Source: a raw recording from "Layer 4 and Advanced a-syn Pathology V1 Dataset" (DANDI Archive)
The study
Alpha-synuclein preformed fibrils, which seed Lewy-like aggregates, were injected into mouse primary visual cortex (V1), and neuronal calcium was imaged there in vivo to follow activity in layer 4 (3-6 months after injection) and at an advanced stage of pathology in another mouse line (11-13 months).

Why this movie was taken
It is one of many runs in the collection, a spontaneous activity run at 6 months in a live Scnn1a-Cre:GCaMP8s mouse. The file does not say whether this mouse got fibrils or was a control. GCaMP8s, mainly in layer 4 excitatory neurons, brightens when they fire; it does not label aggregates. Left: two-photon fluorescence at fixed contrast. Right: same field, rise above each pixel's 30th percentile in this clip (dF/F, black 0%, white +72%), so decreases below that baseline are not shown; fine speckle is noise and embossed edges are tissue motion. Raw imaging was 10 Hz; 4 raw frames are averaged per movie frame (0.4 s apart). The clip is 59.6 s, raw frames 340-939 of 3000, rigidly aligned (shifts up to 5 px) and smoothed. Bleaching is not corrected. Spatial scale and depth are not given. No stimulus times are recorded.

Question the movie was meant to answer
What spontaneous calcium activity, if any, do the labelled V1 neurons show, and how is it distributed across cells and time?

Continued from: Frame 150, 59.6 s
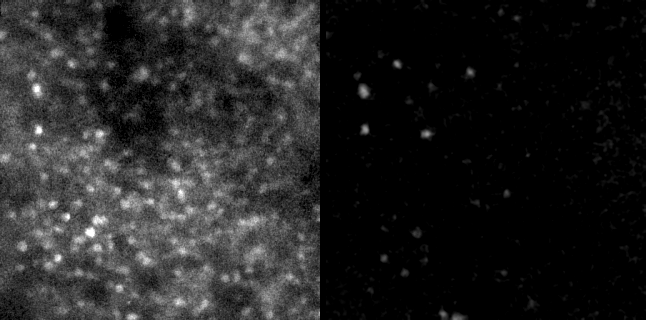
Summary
Excitatory neurons in V1, mainly in layer 4, receive thalamic input that local cortical excitation amplifies (PMC5199194); GCaMP8s reports their firing as calcium transients that rise quickly and fade more slowly, with a half-decay of about 0.14 s in mouse V1 (PMC10060165). Firing was sparse and kept changing hands among scattered cells. At 0.0 s about thirty somata stood out over a field-wide neuropil elevation of about 15%, which fell by 0.8 s. Neuropil then rose and fell repeatedly, from a maximum at 2.4 s through later peaks (9.2, 13.6, 16.0, 18.8-20.0 s) and many pulses of about 0.4 s (26.0, 32.4, 33.6, 36.4 s) to its deepest low at 56.8 s. Somata kept their contrast and sharpness through most of these, so shared input is a likelier source than focus shifts; motion clearly contributed at 4.0, 18.4 and 54.8 s. Local groups fired on the left (2.4-10 s), at upper centre-right (27-32 s) and in the lower left (34.8-36.4 s). Some single neurons kept firing through neuropil lows: one upper-left neuron, raised from about 9 s and strongest from 23 to 36 s, and one beside the vessel shadow from 48.4 s to the end. By 59.6 s shared signal was near zero, with a few mostly left-sided cells active.

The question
The movie answers it partly. Spontaneous activity is clear: different, compact somata brighten at 0.0, 11.2, 33.2, 44.4 and 59.6 s, most remaining near baseline at any moment. Many bouts last one to a few seconds, some ten or more. Soma brightening is commoner when neuropil rises than when it falls, so part of the drive is probably shared, but many cells fire while neuropil is low (33.2, 59.6 s), and no lasting field-wide synchrony appears. How much of the neuropil fluctuation is local rather than out-of-focus activity remains unclear, and late values carry up to about 5% of uncorrected bleaching. Single spikes cannot be counted, and possible visual input is unrecorded. With treatment unknown and no comparison, it says nothing about alpha-synuclein effects.

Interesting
Long single-cell bouts. The upper-left and shadow-edge neurons stayed raised for more than ten seconds, far beyond GCaMP8s decay. This could mean persistent synaptic drive or high intrinsic excitability. Confidence: fairly high for sustained calcium, low for cause. Test with faster imaging and targeted patch recording.

Local groups and relays. Neighbours in the left and lower left fired together or in succession, suggesting shared thalamic input or mutual excitation. Confidence: moderate for grouping, low for relay, since chance and neuropil contamination remain. Test correlation against distance over the full run with neuropil subtraction and shuffled timing, then stimulate single cells optically.

A persistently bright cell that also fires. One lower-left neuron is at or near the display limit in raw fluorescence throughout, so its baseline is high. It shows little dF/F at 11.2, 44.4 and 59.6 s, yet bursts at 30.4-37 s and 54.0 s, so it is not silent or saturated with calcium. Strong expression or raised resting calcium could explain the baseline. Confidence: low for mechanism. Test with a calcium-independent marker, lifetime calcium imaging and, afterwards, phospho-synuclein staining.

